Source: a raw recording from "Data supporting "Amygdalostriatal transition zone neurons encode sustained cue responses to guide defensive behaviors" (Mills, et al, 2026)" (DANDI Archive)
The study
The authors image neurons of the amygdalostriatal transition zone (ASt), between the amygdala and the tail of the striatum, in freely moving mice given reward and shock tones, to ask how these neurons represent threat and reward cues and how this relates to defensive behaviour.

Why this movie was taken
It is one of many trials collected to compare cell types, cues and unpaired controls. Male Drd1a-Cre mouse 6921, trained on both tones; Drd1a-expressing ASt neurons carry a calcium indicator (not named) that brightens with activity. One-photon head-mounted Miniscope. Left: fluorescence, mostly out-of-focus glow, fixed contrast. Right: smoothed local change above each pixel's baseline (30th percentile of this clip), diffuse background subtracted; active cells would be bright spots, paired light and dark edges residual motion. 159 frames over 21.07 s (about 0.13 s each, two raw frames averaged); authors' motion correction, no bleaching correction. Scale not recorded. Shock-predicting tone starts at 8.7 s (nominally 10 s); shock delivery not logged. Reward port visits: 4.3-4.4 and 18.8-19.0 s. Tracked body speed was highest around 5.5-6.6 and 19 s, with a smaller rise around 11-12 s.

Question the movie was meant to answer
Does the activity of these neurons change around the shock-predicting tone, in which places and when, and how does any change relate in time to the tone and the mouse's movement?

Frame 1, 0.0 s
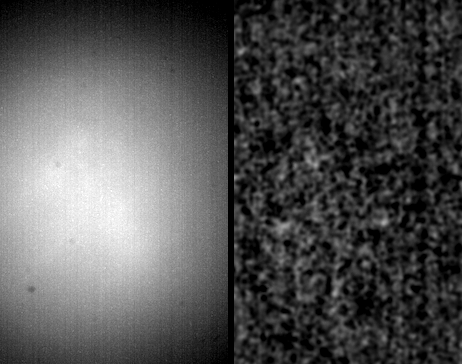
The Drd1a-expressing neurons of the ASt are, from other work, largely GABAergic, striatal-type projection cells. Such cells rest at hyperpolarized potentials and fire little until convergent excitation, here probably from auditory thalamus, cortex and the lateral amygdala, depolarizes them. D1 receptors couple to cAMP signalling, so dopamine can increase their response to that input and help strengthen the synapses that carry a learned cue. When a cell fires, calcium enters through voltage-gated channels and its indicator brightens, typically within a fraction of a second, then fades more slowly as calcium is pumped out. Single spikes may go undetected, and a drop in firing is hard to see in a cell that is already quiet.

The trial asks whether a tone this mouse has learned to associate with shock recruits some of these cells, and whether any recruitment follows the tone or the mouse's movement. The tone is still 8.7 s away, so this is pre-cue activity. The population appears to be in a low-activity state: the broad glow pools light from many labelled cells and processes above and below focus, and the local-change map shows only faint mottling. A few slightly brighter patches in the lower half could be weakly active somata, but one frame cannot separate them from noise.

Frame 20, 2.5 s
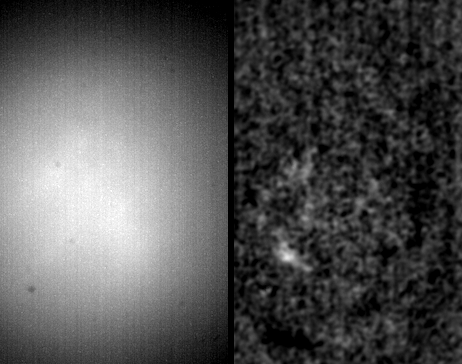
A local group of Drd1a neurons, or one cell with a process, may have become active well before the tone, together with a weak rise across the labelled population. At the margin of the brightest labelled region, an elongated patch emerges by about 2.1 s and is clearly brighter at 2.5 s. The pooled glow, lowest at 1.9 s, climbs about 1.5% by 2.5 s, so out-of-focus cells may share the input, or a focus change may lift both.

The mouse is almost still for the first 2 s, and the rise comes as tracked speed first leaves zero. Arousal or the start of movement could therefore excite the cells, but one event cannot show that. The tone is still about 6 s away and the port visit later too, so neither caused it. The patch has no matching dark edge, which favours activity over lateral displacement.

Two compact sites, one low in the field and one at its lower margin, stay darker than their usual level until about 2.4 s. They could be quiet cells or structures out of focus. The faint patches noted at 0.0 s did not persist, so they were probably noise.

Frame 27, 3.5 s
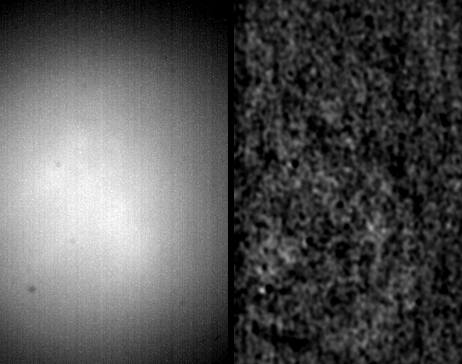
The local rise was transient: it peaked around 2.7-2.9 s, shrank to a weak, rounder patch by 3.2-3.3 s and had nearly gone by 3.5 s. If Drd1a neurons produced it, a brief burst ended and calcium was cleared in well under a second. Fast indicators allow this; recent GCaMPs have half-decays of about 0.14-0.28 s in visual cortex (PMC10060165).

Other features make a single local burst less likely. The diffuse rise in the brightest region and a second elongated patch across the field strengthened by 2.8-2.9 s and faded over nearly the same period, while the pooled glow rose about 2% and fell with them. Such synchrony could reflect shared input to many cells, but also a small change in focus. Lateral displacement explains the rise poorly, because fixed specks show little image shift until after 3 s, as the streak is already dimming and changing shape. The tiny bright-dark pair at 3.5 s lies on such a speck and marks that shift, not a cell. Neuronal activity and axial movement both remain possible. The signal had largely returned to baseline before the port visit and well before the tone.

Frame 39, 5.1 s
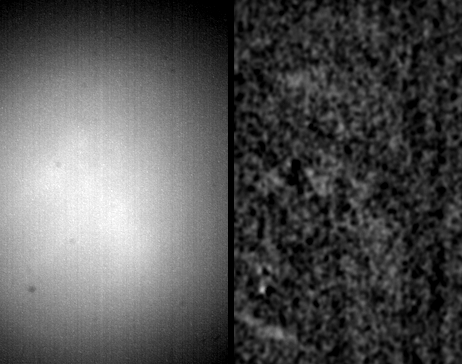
No Drd1a neuron can be seen clearly switching on around the port visit; the tissue probably shifted slightly against the lens instead. By 4.0 s a faint curved band lies beside a dark patch low in the field. This patch is the same compact site that was dark until 2.4 s, so it looks like a fixed structure dimming again, such as a quiet cell or one out of focus, rather than simply the shadowed edge of the band. At the opposite lower margin, where the other early dark site lay, a bright streak appears beside a dark one by 4.3 s; by 5.1 s the dark one is gone and the streak has spread toward its place. Such joined edges fit displacement or a focus change better than cells filling with calcium.

The fixed specks show the image shifting by a fraction of a pixel around 3.3-3.7 and again from 4.5 s, which supports movement. The pooled glow rises about 1% between 4.3 and 4.8 s and a weak patchy rise appears in the brightest region, so out-of-focus activity is also possible. These changes began before or around port entry and before the fastest running, and the tone is still over 3 s away.

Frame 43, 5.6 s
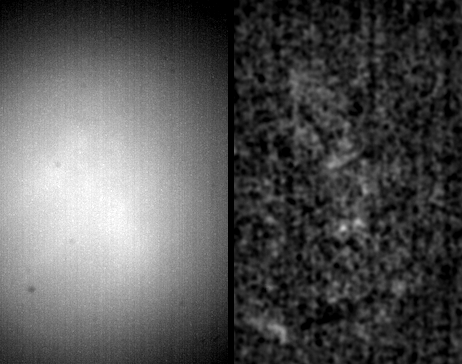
Two neighbouring Drd1a neurons may be becoming active as the mouse reaches its fastest running. A pair of compact spots appears faintly in the brightest labelled region at 5.3 s, is clear by 5.5 s and persists at 5.6 s. Neither has an obvious matching dark edge, and a rise over two or three frames fits calcium accumulating during a short burst. A third patch, in the upper part of the field, builds from 5.0 s, is clearest at 5.2-5.3 s and is already spreading and fading by 5.6 s. Shared excitatory input, perhaps related to locomotion, could recruit all three.

The tissue is also shifting. The fixed specks move back by nearly half a pixel between 5.2 and 5.6 s, just as the pair appears, and a rounded patch nearby becomes a slanted streak with a dark line alongside. The streak at the lower margin changes shape while a dark patch develops next to it. A change in focus or vessel position during running could therefore expose static bright structures and mimic these rises. Whether the spots decay independently of the edges will help decide. The tone is still about 3 s away, so it cannot be the cause.

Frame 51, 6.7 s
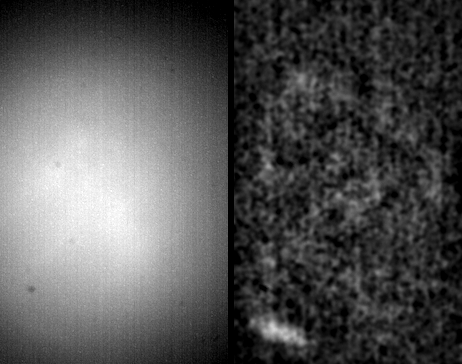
The two candidate Drd1a neurons do not decay together: one is down to about half by 6.0 s, while the other fades gradually and is still near half its peak at 6.3-6.5 s. The neighbouring streak with its dark line and the dark patch at the lower margin have already disappeared by 6.0 s. This partly separates the slower spot from the moving edges, so a brief burst there stays possible. Because the pair appeared during an image shift as the mouse ran, however, tissue movement remains at least as likely.

The lower-margin streak behaves differently: it persists, weakens around 6.1-6.3 s, then broadens and brightens by 6.5-6.7 s, as the fastest running ends. Its elongated shape and long duration since 4.3 s could reflect a vessel changing position or blood volume, which alters how much light is absorbed. Activity in a group of processes or an elongated cell cannot be excluded. The tone is still 2 s away, and no cell has clearly been recruited by running.

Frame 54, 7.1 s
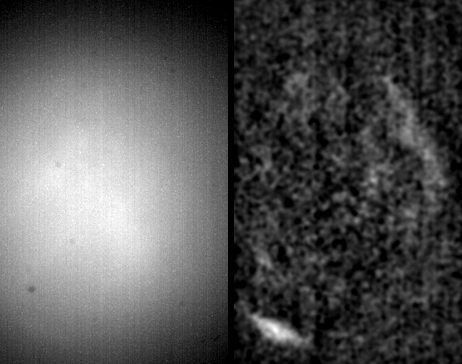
The tissue or its blood vessels are probably still resettling against the lens as the fastest running ends, with no Drd1a neuron clearly recruited. A long curved band emerges along the flank of the labelled field at 6.8 s and strengthens through 7.1 s, while the streak at the opposite lower margin becomes narrower and brighter. The band is far longer than the compact spots expected of somata, and both features lie where the glow falls off, so a slight shift in focus could brighten both together. A vessel moving or holding less blood would also let more light through. The band has no clear dark partner, so shared calcium entry in a bundle of processes remains possible.

The upper-field patch seen at 5.2-5.3 s returns at nearly the same place around 6.8-6.9 s and is weaker by 7.1 s. Its recurrence marks a real structure, perhaps a soma, but it brightens with the band and streak, so firing cannot be separated from a focus change. A tiny spot elsewhere in the field barely exceeds the noise. These changes precede the tone by more than 1.5 s, so the pre-cue baseline is not steady, and a similar band after tone onset would not by itself indicate a cue response.

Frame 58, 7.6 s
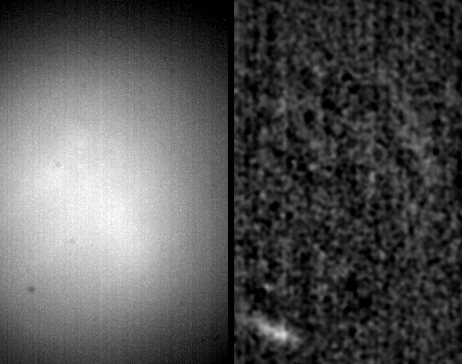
The labelled tissue is probably returning to its earlier position or blood volume after the run, leaving the Drd1a population near baseline about 1 s before the tone. The long band along the flank fades steadily from 7.2 s and is only a trace by 7.6 s. The lower-margin streak dims over the same period but persists. Their overlapping decline fits a shared change in focus or vessels, while the streak's persistence suggests that local displacement or blood volume has not fully recovered. A common fall in calcium in two groups of processes is still possible.

The tiny spot within the field deserves slightly more weight than I gave it at 7.1 s, because it stays in one place through 7.5 s and is just visible at 7.6 s. That favours a real structure over random noise, perhaps a weakly active soma. However, it stretches along the camera's column pattern and dims with the band, so spiking is not established.

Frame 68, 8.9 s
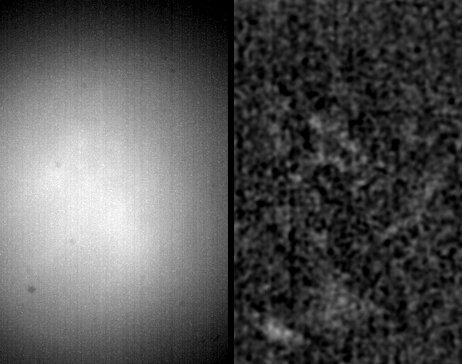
Drd1a neurons show no clear recruitment by the tone in its first 0.2 s, though that leaves little time for spiking to build a detectable calcium signal. A compact patch at the upper side of the brightest region is absent at 8.3 s, visible by 8.5 s, similar at 8.7 s and weak by 8.9 s, when the rise there has become broader and patchier. Because it began before the tone, the cue cannot have started it, and it did not grow once the tone came on.

A diffuse rise low in the field emerges around 8.7-8.8 s and is stronger by 8.9 s, so close to tone onset that its order relative to the cue cannot be told. It could be early out-of-focus activity, but it lies close to a dark patch that was present until 8.0 s, and the lower-margin streak dims at the same time, so a shift in focus or blood volume is at least as likely. A faint oblique line also appears. The tiny spot at 7.6 s did not clearly persist, so the extra weight I gave it was unwarranted.

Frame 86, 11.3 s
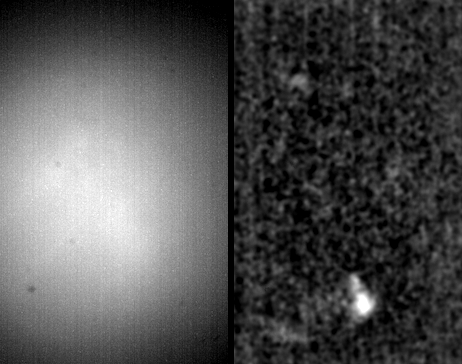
A Drd1a neuron, or a tight cluster, probably begins sustained firing during the shock-predicting tone, the strongest sign of activity so far. The diffuse low-field rise weakens around 9.3-9.6 s, returns from about 9.9 s and becomes a compact spot at its edge by 10.5 s, which sharpens in place by 10.9 s and is far brighter at 11.3 s. It has no matching dark edge, the fixed specks move little, and the lower-margin streak stays flat until about 11.1 s. Calcium building up over repeated spikes explains this better than tissue shift. The tapered extension could be a proximal dendrite or a second cell.

By 11.3 s the streak and a faint spot higher in the field also brighten, so a modest shared change in focus may add to the last part of the rise. The spot is only a candidate cell; most of the field shows no recruitment.

The rise starts about 1.3 s after tone onset and is compact by 1.8 s, late for a direct auditory response. Slowly building excitation, an expectation of shock or preparation to move could drive it. It begins shortly before or with the modest speed increase, so cue and movement remain entangled.

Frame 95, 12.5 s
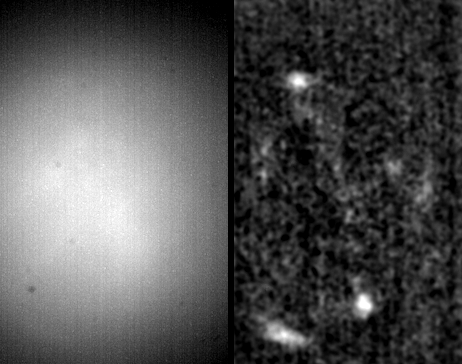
The Drd1a neuron or tight cluster recruited during the tone probably keeps firing at a somewhat lower rate. Its spot is largest around 11.5 s, then contracts in place, but its mean brightness settles at about 85% of the peak, with a small renewed rise near 12.3 s. Calcium that was only being cleared should have fallen further over a second. The tapered extension fades sooner. A thin process can clear calcium faster than a soma, so the extension is probably a dendrite, though a weaker second cell still fits. The fixed position strengthens the case for activity over tissue shift.

A second cell may be joining in: the candidate higher in the field faded by 12.0 s, reappeared at 12.3 s and is suddenly compact and bright at 12.5 s, 3.8 s into the tone and as the modest speed rise ends. However, the elongated streak at the lower margin brightens at the same moment, as it did around 11.5 s, along with faint patches on both flanks. Shared excitatory input could pair the two sites, but so could a shift in focus or blood volume. Independent decay would favour the cell.

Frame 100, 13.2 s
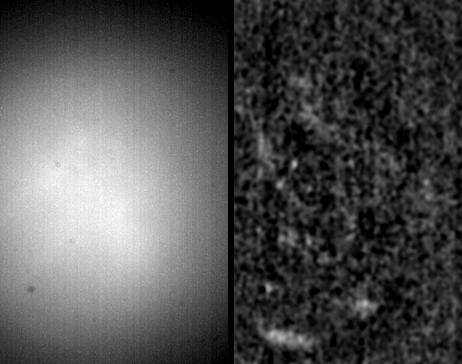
Both candidate Drd1a neurons probably reduce their firing, so their calcium falls although the tone has more than 5 s nominally left. The lower one loses just over half its brightness between 12.5 and 13.2 s and remains a weak patch. The upper one stays bright to 12.7 s and loses about two thirds by 13.2 s, when it is barely above noise, as after a short burst.

The lower-margin streak peaks with the upper spot and dims by more than 40% over the same 0.7 s, and the flank patches fade alongside. The decay is therefore only partly independent, and a shared change in focus or blood volume probably contributes, most of all at the upper site. The lower spot is more secure, because its main rise came before the streak brightened. A thin oblique line near the upper cell at 13.1 s could be a process or a vessel edge.

Neither candidate holds a steady level while the tone continues. Their staggered responses fit a phase of expectation or action around the modest movement, but one trial cannot separate these.

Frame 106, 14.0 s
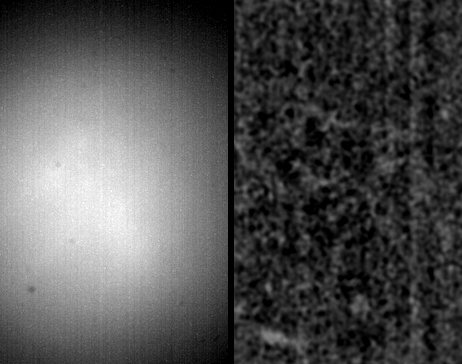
The lower candidate Drd1a neuron, or tight cluster, probably fired a second, shorter burst while the tone continued. Its weak patch brightens in place to a compact peak at 13.5-13.6 s, then fades to a faint trace by 14.0 s. The fall over about 0.4 s is quicker than after the first response, as expected if fewer spikes loaded less calcium. The lower-margin streak changes little during the rise, which favours activity, but both dim from 13.7 s, so a focus or blood-volume change may contribute to the fall.

Bright points beside two fixed specks at 13.2 s mark residual image shift; they are gone by 13.5-13.6 s as the cell peaks, so tissue resettling remains a weaker alternative.

This burst comes nearly 5 s into the tone and after the modest speed rise, making that movement a less complete explanation. The upper candidate stays silent, so the renewed activity is local rather than population-wide.

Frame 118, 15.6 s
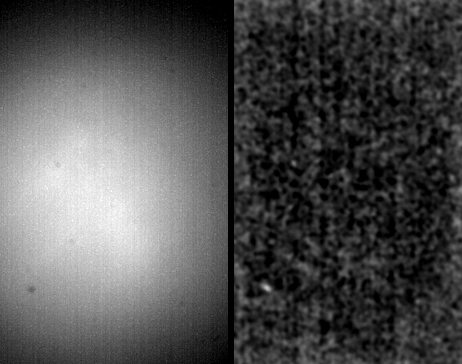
The lower candidate Drd1a neuron, or tight cluster, may have fired a third burst about 6 s into the tone. Its faint trace brightens in place by 14.5 s and forms a broad, bright spot at 15.1 s, as expected if renewed spiking loaded calcium over about half a second. The lower-margin streak dims during this rise, so a shared brightening cannot explain it.

The ending looks less like calcium clearance. The spot nearly disappears between 15.1 and 15.3 s, far faster than after its first response, and the streak's last trace goes with it. A bright point at a fixed speck from 14.5 s onward marks a residual image shift that begins as the spot rises. The tissue probably moved or left focus, hiding the cell, so its absence at 15.6 s does not show silence. The same problem weakens the 14.0 s note's inference that a quicker fall meant less calcium. No other neuron is clearly recruited, and no tracked speed peak accompanies this rise.

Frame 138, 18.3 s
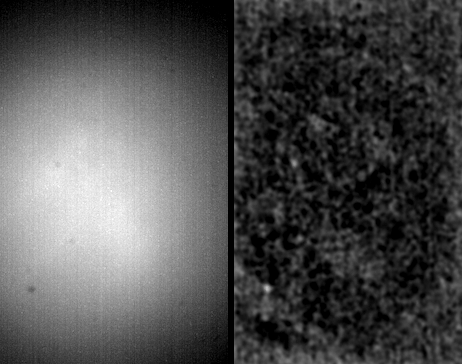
The Drd1a population is at its quietest late in the tone, while the mouse is almost still. Tracked speed has stayed near zero for about 3 s, which could be freezing to the cue, although speed alone cannot show that. The pooled glow sinks to its lowest level of the trial by 18.1-18.3 s, partly because bleaching is uncorrected, and neither earlier candidate visibly fires again.

The tissue is probably also held in a slightly different position. The bright points beside the fixed specks persist, a second is consistently visible from 16.9 s, both are strongest at 17.9 s and both weaken by 18.3 s. Specks on the optics contain no calcium, so their shared change marks residual image shift, not firing.

A diffuse rise low in the field builds by 17.3 s and lasts to 18.3 s. Weak activity in out-of-focus cells or processes could produce it, but no compact soma emerges. At 18.3 s a dark patch beside a faint bright one at the lower margin makes focus or blood volume an equal explanation.

The tone should still be on, so any detectable recruitment was confined to its earlier part, unless the shift hides the cells.

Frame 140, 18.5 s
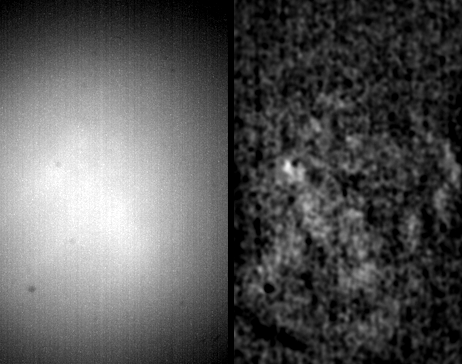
Many Drd1a neurons and their processes are probably activated together near the tone's nominal end. The pooled glow starts up at 18.4 s and jumps about 3% by the next frame, across essentially the whole lens field, while broad, soft patches spread through the brightest labelled region rather than a single soma. Three other trained Drd1a mice show a similar step about 9.7-10.6 s after tone onset, but one unpaired mouse given the tone does not. An unlogged shock, or the reaction to it, is therefore the likeliest trigger. In the neighbouring ventral tail striatum, many D1 neurons respond to footshock and some to movement after freezing (PMC9897731).

Tissue displacement contributes. The mouse goes from stillness to its fastest movement within about a second of the step, and the bright point at the lower speck vanishes by 18.4 s and is dark by 18.5 s. The sideways image shift is less than a pixel, too little to brighten the whole field, though an axial shift could. The dark streak at the lower margin lengthens and the flank band returns. The brightest compact patch adjoins another speck, making it a poor soma candidate. Blood volume normally changes more slowly than this.

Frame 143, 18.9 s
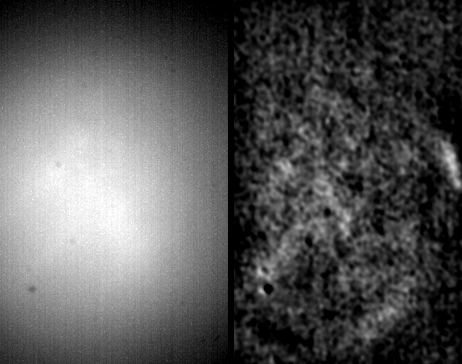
The broad rise across the Drd1a population peaks at 18.7 s, nearly 5% above its level just before the step, and only begins to subside as the mouse enters the port. By 18.9 s the soft patches have lost contrast and rearranged, but the pooled glow still holds about three quarters of its rise. Calcium declining slowly in many out-of-focus cells fits this, as would a lasting change in focus.

The tissue probably keeps shifting. The flank band sharpens from 18.7 s and stays bright, and a slanted band grows at the lower edge, favouring a change in focus or vessels there. The compact patch fades with the dark dot on its neighbouring speck, so it was probably image shift, not a soma. These edges limit what can be said about single cells, but they are local, whereas the glow changed over the whole field.

The rise began before the tone's nominal end (about 18.7 s) and port entry, so neither started it; shock or the sudden movement remain the likelier causes, with shock timing unlogged.

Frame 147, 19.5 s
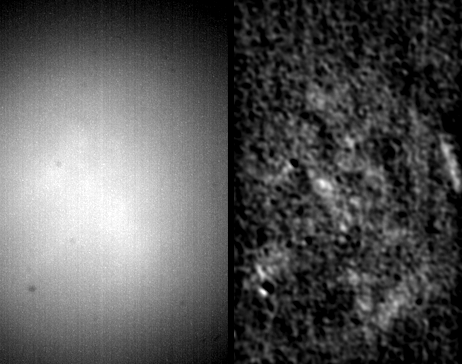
Two Drd1a neurons, or small clusters, may become active just after the tone's nominal end, as the mouse leaves the port. Compact spots emerge from soft patches in the brightest region by 19.1-19.2 s. The lower one is strongest then and fades to a trace by 19.5 s, while the upper one brightens to 19.3 s and becomes broader and rounder. Their different timing fits separate calcium transients better than one shared change in glow. The pooled glow itself dips to about two thirds of its rise at 19.2 s and then climbs again by 19.5 s, so activity across out-of-focus cells may be renewed rather than simply ending. Shock, reward-port behaviour or locomotion could supply the excitation; shock timing is unlogged.

Tissue movement still limits confidence. Both spots shift slightly as they change shape, and by 19.5 s paired bright and dark points have sharpened at two fixed specks. Neither spot adjoins a speck, however, making them better soma candidates than the 18.5 s patch. The flank band thins and the lower slanted band breaks up, so focus or vessels are still changing. Low in the field, a weak patch is just emerging by 19.5 s. Whether the upper spot decays slowly in place will help decide.

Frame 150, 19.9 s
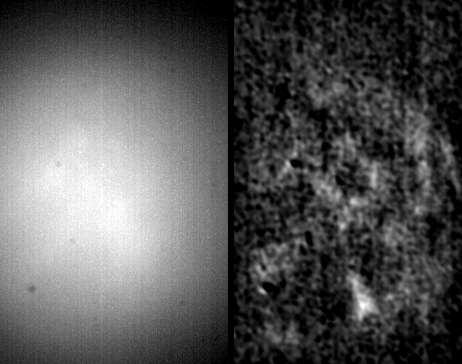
A Drd1a neuron, or tight cluster, low in the field probably fires repeatedly about a second after the tone's nominal end. Its weak patch at 19.5 s brightens in nearly the same place through 19.6 and 19.7 s and is strongest at 19.9 s, as expected if successive spikes load calcium over several tenths of a second. A tapered extension brightens with it and could be a proximal dendrite. This form and low-field location resemble the cell recruited during the tone, so it may be active again.

Meanwhile the flank band, the lower slanted band and the bright points at the specks all weaken, so a shared shift explains this rise poorly. Tissue refocusing remains possible beside the neighbouring dark area. The rise follows the speed peak and port exit; shock, its aftermath or movement could drive it.

The 19.5 s upper candidate becomes ring-like, spreads and fades alongside those edges, making it a less convincing soma.

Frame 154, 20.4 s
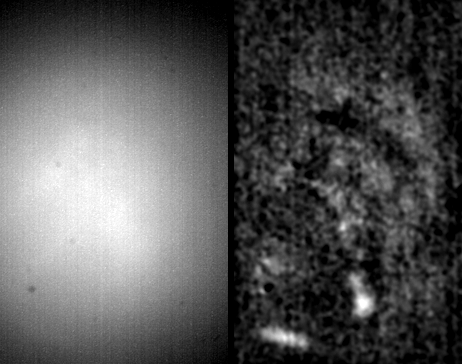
The low-field Drd1a neuron, or tight cluster, probably remains active or calcium-loaded about 1.7 s after the tone's nominal end. Its spot stays bright and becomes rounder and more compact by 20.4 s, while the tapered extension separates into a smaller lobe, perhaps a proximal dendrite or a second cell.

The tissue is probably also returning toward its earlier focus. The lower-margin streak, lost along with this cell at 15.3 s, reappears at 20.0 s and is bright by 20.3 s as the bright points at the specks fade. Some of the rise I credited to repeated firing at 19.9 s may therefore be the cell coming back into view, although it began before the streak returned.

A tiny spot between the brightest region and this cell sharpens by 20.1-20.3 s and weakens by 20.4 s, making it a possible brief transient. The dark patch growing higher up more likely reflects blood volume or a vessel than silenced neurons.

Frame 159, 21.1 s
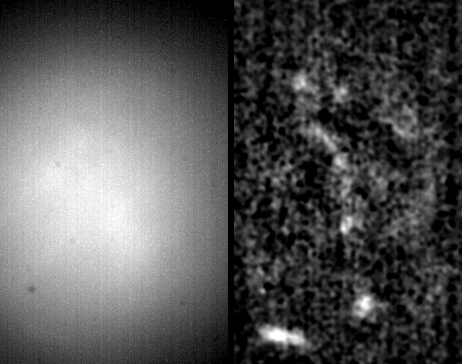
The low-field Drd1a neuron, or tight cluster, is probably firing less about 2.3 s after the tone's nominal end. Its spot dims in place by only about a seventh from 20.5 s, while the smaller lobe fades much further by 21.1 s, the same order as after its first response and consistent with a dendrite. The lower-margin streak stays bright, so a shared loss of focus explains this decline poorly.

Elsewhere, a curved line with dark areas beside it emerges by 20.7 s, and two soft spots appear above it by 20.8 s. One lies at the upper candidate's site from 12.5 s, so that cell may be active again; but it brightens with the streak, as before, and a vessel edge or refocusing remains likelier. The tiny spot I called a possible brief transient brightens again from 20.8 s, slightly displaced, so it may belong to this structure. The pooled glow is still nearly 3% above its level before the 18.4 s step, so the population, or the focus, has not recovered.

Across the trial, this low-field site gives the most convincing cell-like activity, during the tone and again afterward. A steady tone response is not established. A population-wide response near the tone's end is probable, with shock, expectation and movement inseparable.

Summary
Drd1a neurons of the ASt are, from other work, mostly quiet GABAergic cells that fire when convergent excitation depolarizes them. Spiking admits calcium, which brightens the indicator and then clears. Before the tone (0-8.7 s), no cell was convincingly recruited. A streak and a 2% rise in pooled glow at 2-3 s, and patches and bands around running, mixed possible activity with tissue or focus shifts.

The tone brought no clear immediate response. From about 10 s a low-field neuron or tight cluster brightened, peaked near 11.5 s, held most of that level to 12.5 s and dimmed by 13.2 s. It brightened again at 13.5-13.6 s and 14.5-15.1 s, although tissue shift obscures the end of the last rise. A second candidate higher in the field was brightest at 12.5-12.7 s.

Late in the tone the mouse was almost still, no cell stood out and the pooled glow was at its lowest. At 18.4-18.7 s the glow jumped nearly 5% across the whole field and stayed raised to the end. The low-field site brightened again from about 19.4 s and was fading slightly at 21.1 s.

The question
Partly. During the tone, activity probably changes at one low-field site, with a weaker upper candidate. Its rise starts about 1.3 s after tone onset and shortly before or with the modest speed increase. The rises at 13.5 and 14.5 s match no reported speed peak, while the one from 19.4 s follows the tone's nominal end, port exit and the speed peak. At 6.7 s, after the earlier running, the site shows only a weak diffuse rise of about a quarter of its tone peak, so running brought no comparable response, though a small one cannot be excluded. Near the tone's end, a probable population-wide rise appears together with a burst of movement. The 12.5 and 21.1 s frames show the low-field site best; 18.5 s shows the broad rise. One trial with unlogged shock cannot separate cue, expectation, shock and movement.

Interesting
1. The broad rise at 18.4-18.7 s probably reflects the shock or the reaction to it. Three other trained Drd1a mice show a step about 9.7-10.6 s after tone onset, and one unpaired mouse does not. D1 neurons in the neighbouring ventral tail striatum respond to footshock (PMC9897731). I am fairly confident of the timing but not of the cause; logged shocks, omitted-shock trials and a calcium-independent reference fluorophore would test it.

2. The low-field site brightens at the same place, within about a pixel, at 12.5 and 21.1 s. One neuron may participate both in threat expectation and in the period after the tone. I am confident that the site is the same, but not that it is one cell. Aligning its activity across trials would test this.

3. The upper candidate and the lower-margin streak rise together around 5-7, 11.5, 12.5 and 21 s, and during the tone their time courses are closely matched. They may share a focus or vascular state, or a common input, which weakens the case for an upper-cell burst. Confidence is moderate; two-photon imaging, or labelling plasma while tracking pupil size, would test it.

